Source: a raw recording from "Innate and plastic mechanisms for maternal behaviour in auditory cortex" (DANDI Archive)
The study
Mouse pups away from the nest emit ultrasonic distress calls, and virgin females can learn to retrieve them while co-housed with a mother and litter. The authors imaged calcium in excitatory or inhibitory neurons of female auditory cortex during tones, pup calls and tempo-morphed calls, to ask how much sensitivity to calls is innate and how experience and oxytocin shape it.

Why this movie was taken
It is one of many recordings, from several mice and co-housing stages, made to compare responses to sounds. This virgin female was imaged in vivo 24 h after she first retrieved pups. Calls with changed intervals between syllables were played; sound times are not stored, so brightening cannot be tied to a particular call. The single grey panel is two-photon imaging of a calcium indicator (type not recorded) in excitatory neurons; a cell brightens as calcium rises with firing. The clip covers 59.14 s, 232 frames about 0.26 s apart, from raw frames 162-395 of 820. A 3-frame running mean (0.8 s) and slight smoothing blur fast events. Contrast is fixed; motion and bleaching are uncorrected, so shifts may be tissue movement or focus change. Scale and orientation are unknown. The excerpt was not chosen for its content and may be uneventful.

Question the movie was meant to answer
Do excitatory neurons in this field change their calcium signal while tempo-morphed pup calls are played, and if so which ones and when?

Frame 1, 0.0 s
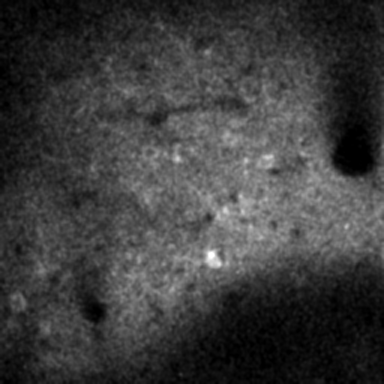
Excitatory neurons of auditory cortex sit here in a dense felt of their own dendrites and axons, and that neuropil supplies most of the diffuse indicator signal. Sound reaches these cells through thalamic and local cortical synapses, while inhibitory neurons limit how long and how strongly they fire. Each spike opens voltage-gated calcium channels; calcium binds the indicator within a fraction of a second and is then pumped out more slowly, so a burst should appear as a fast rise and a slower fall. The experiment asks which of these cells are driven by pup calls whose syllable timing has been altered, one day after this female began retrieving.

At this moment the population looks mostly quiet, with only a few somata standing out from the neuropil. Several are faint rings, as expected when indicator fills the cytoplasm but is kept out of the nucleus. One compact cell beside the large shadow is much brighter and looks filled; it may be firing, or may simply hold a lot of indicator or have it in the nucleus, and only its later time course can tell. The unlabelled gaps are probably blood vessels: a thin branch crossing the tissue, rounder profiles of vessels cut across, and broad shadows probably cast by larger surface vessels.

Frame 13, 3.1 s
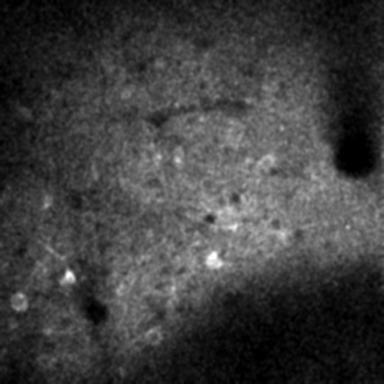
A few excitatory neurons become active one after another while most of the population stays quiet. The clearest is a soma beside the small vessel shadow. It was nearly indistinguishable from neuropil at first, emerges by 0.5 s, climbs to a peak near 1.8 s, dips by 2.8 s and is climbing again at 3.1 s. A rise over more than a second outlasts the 0.8 s averaging, so it probably reflects a train of spikes adding calcium faster than pumps remove it, and the second climb probably marks renewed firing.

A ring-shaped cell near the edge of the large shadow brightens to about 1.8 s and then fades. The ring-shaped cell farthest to the side does the reverse: it starts bright, fades almost to nothing by 1.8 s and returns strongly between 2.6 and 3.1 s. These staggered times argue against one shared focus shift and suggest separate inputs, whether call-driven or spontaneous. The thin neurite near the first soma at 3.1 s could be calcium entering a dendrite or a slight change of plane.

The compact bright cell stays steady, which favours high resting indicator signal over a burst.

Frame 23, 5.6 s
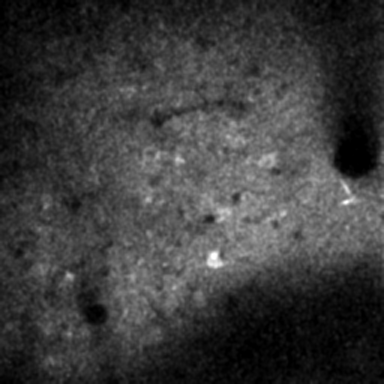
The active excitatory neurons are now mostly recovering, after two more joined briefly. By 3.6 s a soma in the middle of the tissue emerges from the neuropil, and the ring-shaped cell near the large shadow brightens for a second time. Their near-coincident rise could reflect shared input, but no sound times can confirm it.

Calcium then falls at different rates. Both ring-shaped cells fade sharply by 4.4 s and are nearly lost by 4.9 s, whereas the soma beside the small vessel shadow declines from about 3.8 s and remains faintly visible at 5.6 s. These slow falls fit pumps clearing calcium as firing stops, while the steady compact cell argues against a field-wide focus loss.

The earlier neurite disappears by 3.6 s while the soma beside it stays bright. At 5.6 s a branched process abruptly brightens beside the large round vessel. It is probably a local calcium event in a dendrite or axon, although the small vessel's altered outline leaves a slight focus shift possible.

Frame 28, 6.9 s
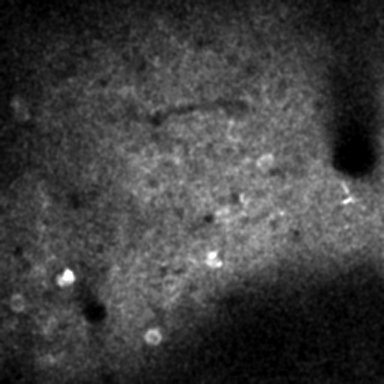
The same small set of excitatory neurons becomes active again. The soma beside the small vessel shadow, still only partly recovered, rises steeply between 6.1 and 6.7 s and then levels off. That takes about as long as the averaging window, so the underlying calcium rise could be faster than its first, slower climb, probably a denser burst of spikes.

The ring-shaped cell farthest to the side appears at 6.1 s, is strongest near 6.4–6.7 s and is fading by 6.9 s. The one near the large shadow emerges only at 6.7 s and is still brightening. The far cell also led at about 3.2 s, with the near one following by 3.8 s, so the pair may share an input that reaches or drives them at different rates. Two repeats cannot establish a chain, and the near cell also brightened at 1.8 s when the far one was dim, so each probably has inputs of its own, whether from calls or ongoing cortical activity.

The branched process beside the large vessel climbs for about a second to a peak near 6.4 s and is now dimming. That course suits calcium in a dendrite or axon, but the small vessel keeps its altered outline over the same time, so a slight plane shift remains possible.

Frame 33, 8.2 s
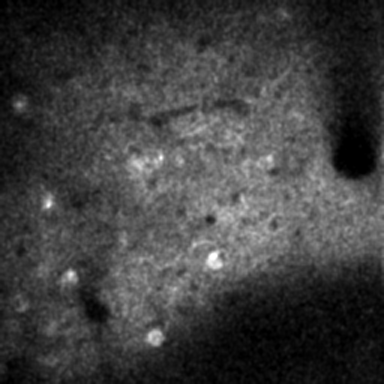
Activity in the excitatory population is spreading to more cells while earlier ones recover. The ring-shaped cell near the large shadow peaks around 7.2–7.4 s, when its cytoplasm outshines the dark nucleus, and then fades smoothly; that steady fall is what clearance of calcium after a burst would produce. The soma beside the small vessel dims in the same way from 6.9 s.

Two somata at the side of the field join. The outer one strengthens from about 6.9 to 7.4 s and stays bright, and the other emerges by 7.7 s and climbs through 8.2 s. A cluster in the mid-tissue neuropil brightens abruptly only at 8.2 s, together with a fine curved neurite beside the compact cell and a process crossing the thin vessel, which makes that vessel look interrupted. Somata and neurites brightening within half a second of each other suggest shared input, either from a call or from spontaneous network activity.

The branched process by the large vessel fades away as the small vessel regains its earlier outline, so a slight shift of plane may explain that one. The other vessels and unlabelled gaps stay as sharp as before, so a large shift is unlikely to explain the rest.

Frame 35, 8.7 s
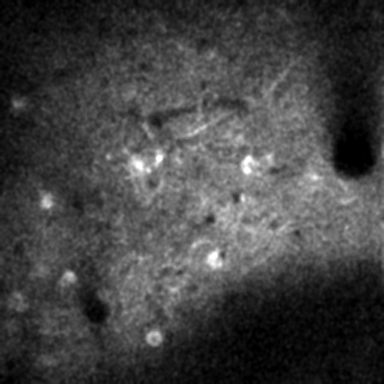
A broad, brief burst of activity sweeps the excitatory network, the widest so far. Between 8.2 and 8.7 s the mid-tissue cluster keeps brightening, and a C-shaped profile, probably cytoplasm partly wrapping a nucleus, emerges by 8.4 s and is much stronger by 8.7 s. Separate processes light up with them: one beneath the thin vessel, one crossing it, others below the cluster and near the large round vessel. The diffuse neuropil, where dendrites and axons too fine to resolve are packed, also rises by several per cent. Vessels and unlabelled gaps stay sharp and stand out more against it, so common synaptic drive making many dendrites and some somata take up calcium explains this better than a new cut through the tissue. A shift of a micrometre or two could still add some of the thinnest processes, because small structures change strongly over a few micrometres of depth [PMC7318612].

The participants differ in timing. The side soma peaks at about 8.4 s and begins to soften while the cluster and C-shaped cell are still climbing, and the soma beside the small vessel and the ring-shaped cell near the large shadow go on recovering from earlier bursts. Only some cells were therefore recruited. A pup call could drive such an event, but spontaneous network bursts look the same.

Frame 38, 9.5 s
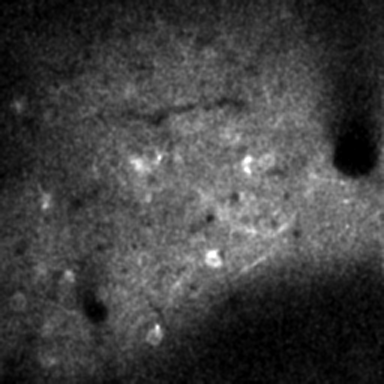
The network burst passes its peak, and its parts recover at different speeds. The neurites around the thin vessel fade within about half a second, so the vessel again looks continuous, while two converging processes in mid-tissue brighten by 9.0–9.2 s and a long straight one lights up along the large shadow. Vessels and unlabelled gaps stay sharp throughout, so this looks like calcium rising slightly later in a second set of dendrites or axons, as when activity moves on through a connected population. Very thin processes could still be helped into view by a small movement of the tissue.

Somata clear more slowly. The mid-tissue cluster dims steadily from 8.7 s and the side soma fades too, while the C-shaped profile reaches its maximum near 9.0 s and stays comparatively bright as a fainter ring-shaped neighbour resolves beside it, probably a separate cell. The fast rise and slower fall of the cluster are those expected of spikes followed by calcium clearance.

The ring-shaped cell near the large shadow keeps fading, but a short profile at its edge brightens from 9.2 s. It rises as the soma falls, so it is probably a neighbouring neurite or a dendrite with its own calcium signal. The compact cell remains bright and steady.

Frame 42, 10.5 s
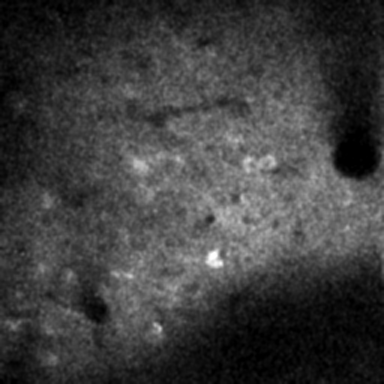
The excitatory network is recovering from its burst, and no new large response appears. The converging processes and the long straight neurite beside the large shadow fade together by about 10.0 s. The mid-tissue cluster keeps dimming and has lost about half of its peak signal roughly two seconds after it, while the bright spot beside it is nearly gone by 10.0 s. Thin processes falling first and cell bodies later is the order expected if pumps clear calcium faster where membrane is plentiful relative to volume. The unlabelled gaps hold their contrast, so loss of focus is a poor explanation.

The C-shaped profile dims steadily and by 10.5 s resembles a ring around a darker centre, which supports its being a soma with a nucleus excluding indicator. Its neighbour becomes a clearer, slightly brighter ring, so a small calcium rise there is possible but unproven.

The soma of the ring-shaped cell near the large shadow fades almost to background, leaving the short profile at its edge as a bright arc. Because that profile stays bright while the ring falls, it probably belongs to a separately active neurite. A short process near the small vessel appears at 10.2 s and a branched one at the side of the field, either small local calcium events or slight movement.

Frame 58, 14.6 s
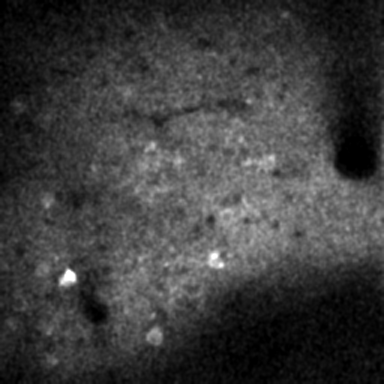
The excitatory soma beside the small vessel shadow now fires strongly twice, the clearest single-cell activity since the network burst. It is faint at 10.5 s and brilliant by 11.3 s, stays bright to about 12.8 s, sinks by 13.8 s and is brilliant again at 14.6 s. Fast rises with a slower fall fit two episodes of spiking separated by calcium clearance. The adjacent vessel changes little and the compact cell stays bright, so focus alone is an unlikely cause. The repeats make this cell a candidate call-responder, but spontaneous bursting would look the same.

Other cells follow their own schedules. The ring-shaped cell near the large shadow shows a smaller rise at about 11–12 s, alongside the first of these episodes, then fades and begins to climb again by 14.6 s. The side soma brightens at 12.3–13.1 s, while its neighbour is fading, so those two are not simply driven together. A small mid-tissue spot strengthens to 13.3–13.8 s and is mostly gone by 14.6 s, possibly calcium in a dendrite or the cap of a soma.

The vessels and unlabelled gaps keep their contrast, so these differences between cells are probably differences in firing.

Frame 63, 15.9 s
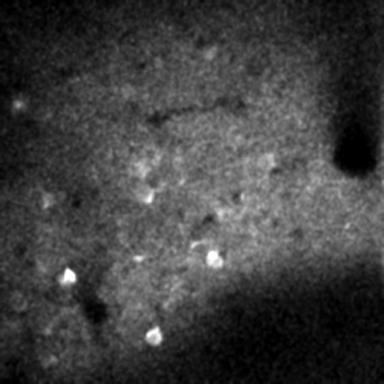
The excitatory ring-shaped cell near the large shadow fires again, now as one member of a second group of active cells. Its dark nucleus becomes clear at 14.8 s, and its cytoplasm brightens from about 15.1 s to a maximum by 15.9 s. It keeps the ring outline through 15.4 s, as expected when calcium rises in cytoplasm around a nucleus that excludes the indicator. The short stub it then gains may be the base of a dendrite or a process lying against it.

From 15.4 s the curved neurite beside the compact cell lights up, a mid-tissue soma and the nearby cluster brighten, and so does the outer soma at the edge of the field. Several of these also took part in the network burst near 8.2–8.7 s. The thin vessel softens a little, but the unlabelled gaps as a whole keep their contrast, so shared input recruiting an overlapping set of cells fits better than a return of the plane to an earlier depth. A small shift could still contribute to the thinnest neurite.

The soma beside the small vessel stays bright, dimming only slightly at the end, as expected for continued spiking or slow clearance.

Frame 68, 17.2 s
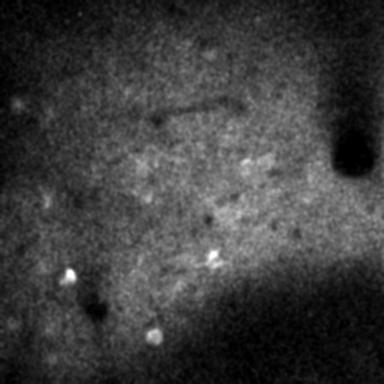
The second group of active excitatory cells passes its peak and recovers. The mid-tissue soma is brightest at about 16.1 s and has lost most of its signal by 16.9 s. The ring-shaped neuron near the large shadow stays bright to about 16.6 s, then dims steadily to a soft, weaker disc by 17.2 s, as expected if firing slackens and pumps clear calcium. The curved neurite beside the compact cell and the small bright process in nearby neuropil fade by 16.6 s, ahead of the cell bodies.

Towards the end of this interval the tissue probably starts to move. The unlabelled gaps and the thin vessel begin to lose contrast from about 16.9 s, the compact cell breaks into unequal lobes with a fine process beside them, and a small profile appears next to a faint soma in mid-tissue at 17.2 s. Changing calcium alone would not do all of this, so the last part of the fading cannot be read securely as clearance.

The soma beside the small vessel stays bright while changing shape, which suggests continued spiking or slow clearance.

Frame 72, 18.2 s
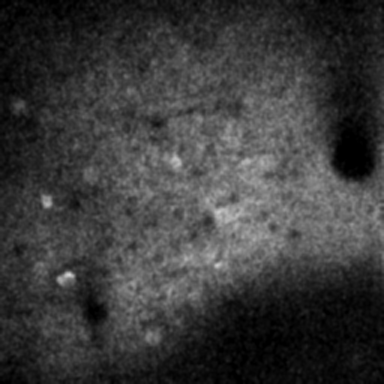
The tissue now moves clearly through the imaged plane, so cell bodies are being exchanged and no burst can be isolated. The strongest evidence is the compact cell, bright through all the earlier activity: it dims in steps from 17.4 s and is a small remnant by 18.2 s. Calcium clearance could dim it, but the thin vessel and the unlabelled gaps, which carry no indicator, lose contrast over the same second, and calcium cannot do that. While this lasts, that cell cannot serve as a steady reference.

The soma beside the small vessel flattens and dims, and the ring-shaped cell near the large shadow keeps fading. Both had recently been active, so clearance may contribute, but movement would do the same.

Two profiles brighten against this trend. A small mid-tissue profile emerges from 17.4 s and is clear by 17.9 s, and the side soma condenses into a compact bright body by 17.9 s. Local firing is possible, but entry into the plane is the simpler explanation. The movement probably comes from the animal itself, although nothing here records its behaviour.

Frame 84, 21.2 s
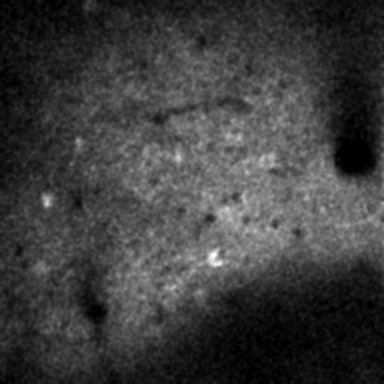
The tissue is probably moving back and forth through the imaged plane, so most brightening here reflects which cells are being cut. The compact cell returns from a small remnant to most of its earlier brightness by 19.2 s, dims to a minimum near 20.5 s, and is bright again at 21.2 s with a dark, nucleus-like notch. The unlabelled gaps follow it, losing about a sixth of their contrast again at 20.0–20.5 s and regaining it afterwards, which confirms movement as the cause of its earlier loss.

The side soma does roughly the reverse, weaker at 19.2 s and strongest at 20.7 s, as expected of cells at different depths. A small body with a thin tail, probably a soma with its dendrite, emerges from 19.7 s, peaks at about 20.5 s, then fades. Both are brightest when the gaps are faintest, so a shared shift of depth explains them better than shared input, although firing could add to either.

The soma beside the small vessel dims to near nothing by 19.7 s and does not return, through calcium clearance, departure from the plane, or both. The ring-shaped cell near the large shadow is also lost by 21.2 s.

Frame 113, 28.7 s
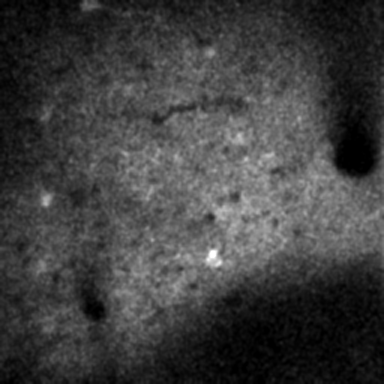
The clearest new activity is probably a strong spike burst in an excitatory soma between the thin vessel and its ring-shaped neighbour. Only a faint profile marks it at 21.2–23.8 s; by 25.1 s its cytoplasm is brilliant around a darker, nucleus-like centre. It peaks near 25.9 s, shrinks to a small spot by 27.4 s and is faint at 28.7 s. The neighbouring ring, the thin vessel and the unlabelled gaps hold steady during the rise, so calcium entry fits better than a new cut.

A second soma, across the thin vessel, appears by 25.9–26.1 s, shows fine dendrite-like processes and peaks near 26.5 s, about half a second after the first. Its processes filling with it suggest a real burst. It is already fading at 27.4 s, when the tissue moves again.

That movement is clear at about 28 s: the thin vessel and unlabelled gaps lose contrast, the compact cell dims by half and recovers by 28.7 s, and the second soma vanishes and partly returns. The side soma reappears at the same moment, so its return is probably a change of depth. Earlier, near 22–23 s, the ring-shaped cell near the large shadow briefly returned, through firing or recovery from the previous movement.

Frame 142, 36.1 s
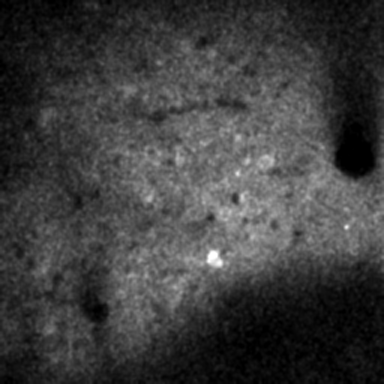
Most of these excitatory neurons are quiet, but a mid-tissue soma touching its ring-shaped neighbour probably bursts twice. It is inconspicuous at 28.7 s, brilliant at 30.0 s, reduced to a faint C by 31.0 s, brilliant again at 31.2–31.7 s and nearly lost by 33.5 s. Its shape and place suggest it is the earlier C-shaped cell. Vessels and unlabelled gaps are sharp throughout, so two episodes of spiking fit better than a shift of plane. The curved neurite beside the compact cell also lights up near 30.0–30.2 s and is gone by 31.2 s, much as near 8.2 and 15.4 s; with the gaps unchanged, repeated calcium entry is the likelier reason.

A soma beside the small vessel, probably the repeat burster, brightens at 31.2–31.7 s, in step with the second burst, and is gone by 33.5 s. It reaches only about half of its strongest earlier signal. Two distant cells rising together could share an input. A small mid-tissue spot then brightens near 33 s and fades, probably local calcium.

By 36.1 s the neighbour shows a clear ring and the compact cell remains bright, so the quiet is not wholesale focus loss. Without sound times, none of this can be called call-driven.

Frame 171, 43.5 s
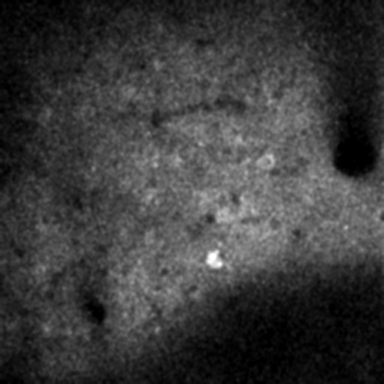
The excitatory population stays mostly quiet for these seven seconds: no soma rises to the brilliance of the earlier bursts. Bursts of that size stayed visible for a second or more, so they would probably have been caught, although single spikes or brief responses could be missed. The compact cell stays bright and the thin vessel remains traceable throughout, so the quiet is not a general loss of focus.

The ring-shaped neighbour of the mid-tissue burster shows an outline at 36.1 s, becomes a patchier body by 38.7–39.9 s and regains its dark nucleus by 43.5 s with little gain in brightness. Small depth changes explain this better than firing. A soma among the small vessels likewise softens from a faint ring into a diffuse patch by 43.5 s, through drift or a weak calcium rise.

Sparse firing is common in auditory cortex, but without sound times this lull could be silence, adaptation to repeated calls or inhibition.

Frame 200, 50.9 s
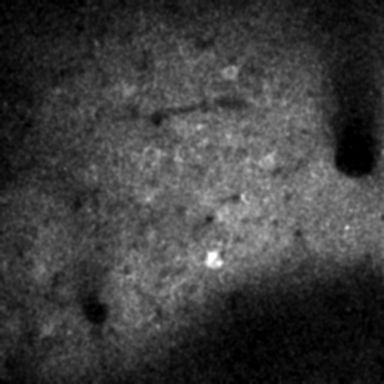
The lull ends with a modest, coordinated burst rather than a strong population response. At about 45.1–45.6 s a soma beyond the end of the thin vessel brightens within a second, together with a tiny profile near the edge of the large shadow and a short process in mid-tissue. The soma then fades slowly: it has lost half its signal about 1.5 s after its peak at 45.6 s, is dim at 47.1 s and nearly lost by 49.7 s. A fast rise with a slow fall, while vessels and unlabelled gaps stay sharp, is the course expected of spikes followed by calcium clearance and fits poorly with a passing change of plane.

The tiny profile behaves differently. It stays bright, brightens again near 47.9 s and is faint by about 50 s. It outlasts the soma's event, so local calcium in a neurite, renewed by further activity, is plausible. A straight mid-tissue neurite joins only at about 48.1–48.9 s and fades within roughly a second, again with the gaps unchanged.

A ring-shaped soma across the thin vessel appears at 50.9 s. Its dark centre suggests an excluded nucleus, but whether it is firing or newly in plane depends on what follows.

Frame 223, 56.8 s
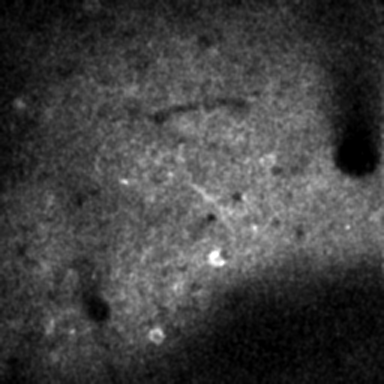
After about four more quiet seconds, an excitatory neuron at the edge of the large shadow appears abruptly, probably the ring-shaped cell that fired in the first 20 s. It is absent at 54.8 s, forms a clear cytoplasmic ring around a dark nucleus by 55.8 s, dims at 56.3 s and brightens again by 56.8 s, so it probably fires twice. Several neurites light up with it: the curved one beside the compact cell and a short process nearby, both gone by 56.8 s, and a straight one in mid-tissue that grows clearer. The curved and short processes appeared together with active somata before, and vessels and unlabelled gaps stay sharp, so a recurring group of cells and neurites driven together fits better than a new cut.

The compact cell opens into a C around a dark centre near 56 s, so a slight shift may accompany this. It cannot easily explain a ring that dims and recovers while the processes come and go on their own schedules.

The ring-shaped soma across the thin vessel peaked near 51.2 s and was gone by 52.2 s. That is quicker than most bursts here, but surrounding structures did not change, so a brief response remains as plausible as a pass through the plane.

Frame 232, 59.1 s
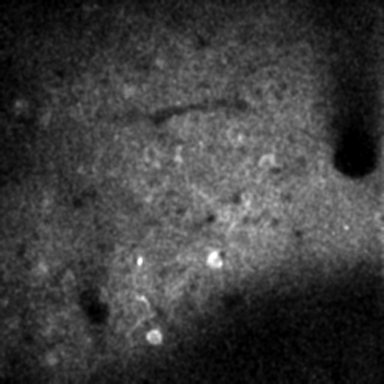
The ring-shaped excitatory neuron at the edge of the large shadow fires its strongest burst of this bout. Its cytoplasm dims from 57.1 to 57.6 s while the ring outline persists, as expected of calcium clearance. It then brightens by 57.9 s, is brilliant at 58.4–58.6 s and is weaker by 59.1 s. The compact cell stays bright and the vessels and unlabelled gaps stay sharp, which argues against a general focus change.

The ring's dark centre fills as it brightens and returns as it fades, so signal from the bright cytoplasm above and below the nucleus probably hides it at the peak. A short process beside the ring cell appears at 57.9 s, just as the soma rises, and a curved one joins it by 58.6–58.9 s. These could be the cell's own neurites filling with calcium, but no continuous link to the soma is visible. A small profile nearby brightens from 58.4 s and persists, perhaps a process cut end-on. The straight mid-tissue neurite fades after 57.9 s on its own course.

The outer soma at the side of the field is also raised, so this is again more than one cell. Without sound times, such repeated activity cannot establish a call response.

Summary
Excitatory neurons of auditory cortex receive thalamic and local input while inhibition restrains them. Spiking admits calcium quickly and pumps clear it more slowly, so bursts appear as fast brightening and slower fading. Here a small, recurring set of cells was active against a mostly quiet population. The soma beside the small vessel burst at 0.5–2, 6.1–6.9, 11.3, 14.6 and weakly at 31.5 s. The ring-shaped cell near the large shadow rose near 1.8, 3.8, 7.4, 11.8 and 15.9 s and again at 55.8–58.5 s. At 8.2–9.2 s a broad event recruited several somata, many neurites and the diffuse neuropil; a smaller one followed at 15.4–16.6 s. Two somata near the thin vessel burst half a second apart at 25.9 and 26.5 s, the mid-tissue C-shaped cell at 9.0, 30.0 and 31.5 s, and a further soma at 45.6 s. The population was quietest from about 34 to 44 s. Vessels and unlabelled gaps show the tissue clearly moving through the plane only at about 17.2–21 s and near 28 s.

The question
The movie answers this partly. Some excitatory neurons do change their calcium signal, and the cells and times above say which and when. The best evidence comes from bursts with fast rises and falls of about one to two seconds while the unlabelled gaps kept their contrast: the soma beside the small vessel, the ring near the large shadow, the C-shaped cell and the soma of 45.6 s. Changes at 17.2–21 s and near 28 s are insecure because the plane moved. Very thin neurites are less secure throughout, since a shift of a few micrometres can alter them. The movie cannot show whether calls or their tempo drove any of this: sound times are missing, and spontaneous bursts would look the same.

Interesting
1. A few cells fired repeatedly while most stayed quiet. In other work, sounds drive strong firing in fewer than 5% of auditory cortex neurons at any instant in awake rats [PMC2214813]. These cells could share call tuning or simply be more excitable. I am fairly sure of the repeats, not the cause. Traces compared across sound and silent trials would test this.

2. The curved neurite beside the compact cell lit up near 8.4, 15.6, 30.2 and 55.8 s, each time with active somata and with the background tissue unchanged. It probably belongs to a neuron that joins these events. A return of the plane to one depth is the less likely alternative. A calcium-insensitive second label would separate them.

3. The widest event, at 8.2–9.2 s, raised the neuropil by 5–7%. It could be a call response, a spontaneous network burst or linked to movement: locomotion speed is carried by excitatory auditory cortex neurons in other mice [PMC10499203]. Sound times plus video of the mouse would decide.

4. The compact cell was bright except when the plane moved and was dimmer from about 21.5 to 26 s. It may hold excess indicator, have high resting calcium or fire tonically; I cannot choose. Volume imaging with targeted electrical recording would distinguish them.

